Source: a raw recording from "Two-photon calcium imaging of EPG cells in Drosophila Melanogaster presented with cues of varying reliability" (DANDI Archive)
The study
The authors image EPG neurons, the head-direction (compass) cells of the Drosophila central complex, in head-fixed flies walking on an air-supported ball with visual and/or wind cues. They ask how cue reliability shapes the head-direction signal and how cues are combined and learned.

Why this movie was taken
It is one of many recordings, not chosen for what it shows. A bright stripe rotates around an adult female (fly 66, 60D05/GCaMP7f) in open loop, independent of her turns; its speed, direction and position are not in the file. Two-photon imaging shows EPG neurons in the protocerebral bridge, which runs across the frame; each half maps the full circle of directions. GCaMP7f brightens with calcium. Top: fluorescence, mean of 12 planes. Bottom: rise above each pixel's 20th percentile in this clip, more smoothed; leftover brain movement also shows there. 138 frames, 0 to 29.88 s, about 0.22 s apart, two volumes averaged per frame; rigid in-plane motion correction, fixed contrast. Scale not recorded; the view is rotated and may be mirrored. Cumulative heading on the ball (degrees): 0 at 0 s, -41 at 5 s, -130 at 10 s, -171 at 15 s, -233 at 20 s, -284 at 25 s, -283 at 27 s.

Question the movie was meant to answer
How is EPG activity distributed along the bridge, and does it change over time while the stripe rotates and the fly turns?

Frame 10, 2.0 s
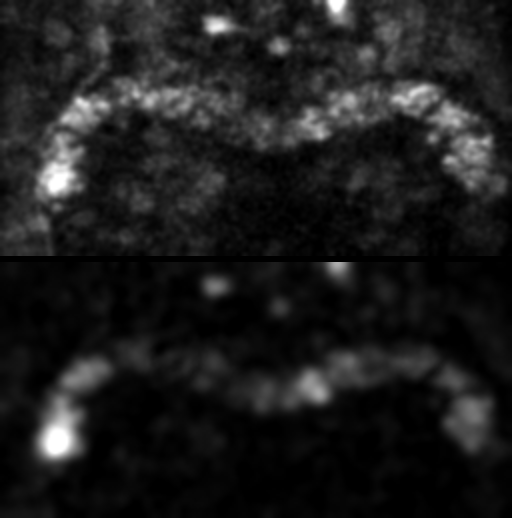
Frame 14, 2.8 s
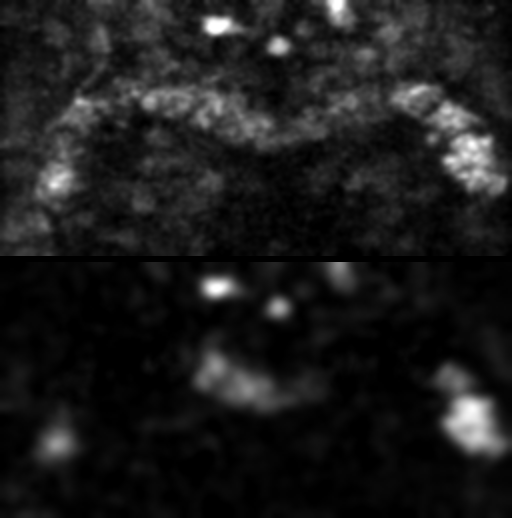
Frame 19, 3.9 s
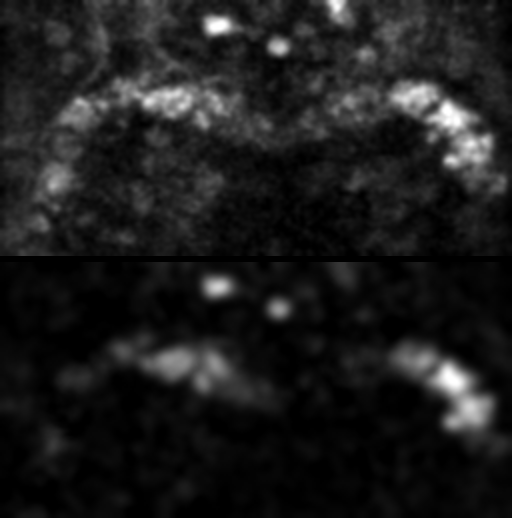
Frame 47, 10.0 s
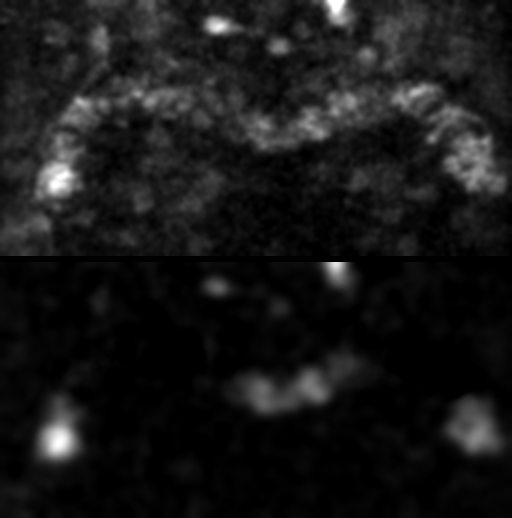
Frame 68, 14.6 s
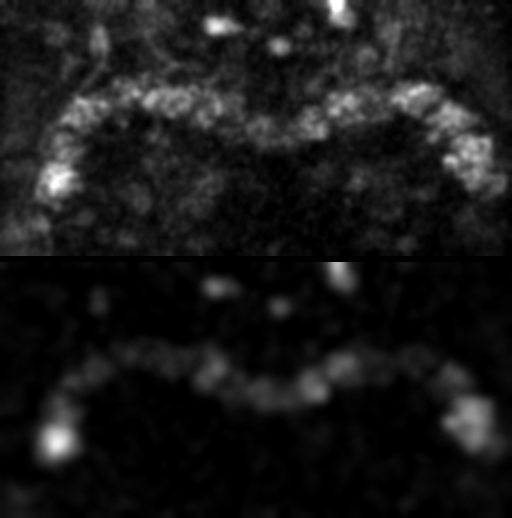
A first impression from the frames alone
EPG bump returns to the same sector every 3.7-3.9 s, whatever the fly's heading does. Seen: mid-half activity peaks at about 1.1, 5.0, 8.9, 12.9, 16.6, 20.5, 24.2 and 27.9 s. The kymograph of one lateral end shows the complementary on/off blocks. The timing holds through large turns and through 24-27 s, when heading changes by about 3 degrees. Inference: a periodic external drive, most simply a stripe turning at about 94 deg/s, entrains the compass. Since the stripe is open loop, its period relative to the fly should not depend on her turns, as seen. An internal oscillation or rhythmic turning attempts finer than the 1 s heading samples are not excluded.

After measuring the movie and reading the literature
Fly compass keeps stripe's beat, rarely circles
While a bright stripe circled one fly, her compass activity came back to the same place about every 3.85 seconds, probably the stripe's own lap time, but in only 1 of 7 beats did it end a full turn on; otherwise it swung back or jumped.

What cannot be tested comes first: there is no stripe log and no darkness clip, so the cause of the rhythm is inferred, and the mechanism is not established.

Seen. In fly 66 the compass bump, shown once in each half of the bridge, visits mid-half eight times with a period of 3.856 s and 0.14 s scatter. Power at that frequency is 12 times the surrogate mean. The halves agree, middle and end alternate, and soma-like spots follow the end, so movement or brightness does not explain it. The clip is the whole file, so excerpting does not create the period.

Inferred. The stripe is very probably the pacemaker. All 5 open-loop movies have a line near 0.26 or 0.52 Hz; the single closed-loop movie has neither. Two lines pass only at preset frequencies. Fly 66 shows one frequency in each of two trials. The protocol includes 90 and 180 deg/s, but the measured speeds are 3-6% faster. Turning is a weaker candidate: some yaw lies at that frequency (p = 0.05), yet heading wobbles 21 deg against 60 deg for the bump, and from 24 to 27 s the bump moves 67 deg with heading flat. 

Corrected. A bump carried round would make 7.7 turns. Here only 1 of 7 cycles nets a full turn, and frames 20-32 show it going out and coming back. Decoders give 0 to -2 turns. Even if every ambiguous stretch is pushed one way, the range is -4.0 to +2.0. Only 2 of 7 cycles are unambiguous; both return. Fly 63, at the same period, laps in 6 of 7 cycles, and extra averaging and noise do not remove her laps. Lap counts elsewhere are 7/15, 2/15 and 1/15.

Why few laps is open. A weakly pulled ring predicts held-out bump velocity in this movie (R2 0.33), but needs an opposing drift and nearly fails in the two other few-lap movies. Input limited to one stripe azimuth does about as well there, though from a wide search. Weak pull is 0.45, gated input 0.35.

Nearest paper opened: PMC11365315, a simulation in which a cue that outruns tracking makes the bump alternate. PMC5306390 predicts jumps for fast stimuli. The source paper's Extended Data Fig. 7 (bottom) covers this protocol but could not be seen. What may be new is a single in vivo case, fly 66 in this trial. The rhythm itself is largely what the stimulus would give.

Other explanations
1. Full entrainment, bump carried round at the stripe's speed. For: fly 63 at the same period, 6 of 7 cycles. Against here: 1 of 7 cycles, visible reversals, bounds -4.0 to +2.0 versus 7.7 turns. 0.04.
2. Fly's rhythmic turning drives it (1 s heading samples resolve 0.26 Hz). For: 22% of yaw variance at that frequency, p = 0.05 (also 29%, p = 0.02 in fly 63 and p = 0.04 in fly 62); the bump is slower when yaw is small, 46 vs 77 deg/s. Against: wobble 21 deg in heading vs 60 deg in bump, correlation of velocities -0.08, movement while heading is flat. Main cause 0.06; contributor plausible, and yaw may be stripe-evoked.
3. Internal oscillator. For: darkness untested. Against: same two frequencies in 4 flies, two frequencies in one fly. 0.02.
4. Input gated to one sector at one stripe azimuth. For: folded map shows two alternating sectors; held-out R2 0.23 here and 0.21 in fly 62, better there than travelling pull. Against: those values are the best of 576 settings, so inflated, and still below 0.33 here. As cause of few laps 0.35.
5. Movement, focus, bleaching. Against: halves agree, sectors alternate. <0.01.
6. Processing. Averaging, smoothing and per-bin scaling could in principle hide laps. Averaging fly 63 again twofold and adding noise leaves 4.6-5.0 of 5.6 laps. The clip is all 276 volumes of its file, so the period is not from excerpting; 12-plane averaging could blur sectors and raise ambiguous moments, not tested. 0.05 as cause of few laps.

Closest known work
Nearest: PMC11365315 (opened, passages): ring attractor simulation where a cue that moves too fast is no longer followed and the bump oscillates between cue and self-motion signals. Same: tracking failure turning into alternation. Different: simulation, far higher speeds, self-motion input present. Left as new: a candidate in vivo case in one EPG recording.
PMC12321575 (opened, passages): same data and protocol; not found in what I read, figure unseen.
PMC5306390 (opened, passages): spiking bridge model; bump slides for slow stimuli, jumps for fast ones. Same: jumps; different: simulation, no paced swinging found.
PMC5328262 (opened, passages): landmark model, transitions between two stimuli; no match found.
PMC5440168 (opened by keyword): no match for the terms used.
PMC10060160 (not opened, abstract only): rodent head-direction drift and reorientation; different species and assay.

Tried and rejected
Against or unhelpful: free-frequency tests in fly 66's second trial (p = 0.36) and fly 62 (p = 0.11); they pass only at preset frequencies chosen after seeing the lines. Held-out weak-pull fits nearly fail in fly 66's second trial (0.12/0.02) and fly 62 (0.05/0.03), a check. Flies 63 and 64 favour a drive direction opposite to their own rotation, so the fitted direction is not evidence of the stripe's. Velocity drive independent of bump position: R2 0.00. Only 2 of 7 main cycles are free of low-vector moments; net turns depend on decoder, 0 to -2.0. My first draft said fly 64 mostly laps; the count is 7 of 15, so that is withdrawn. Stripe log, darkness and other speeds in this fly could not be tested.

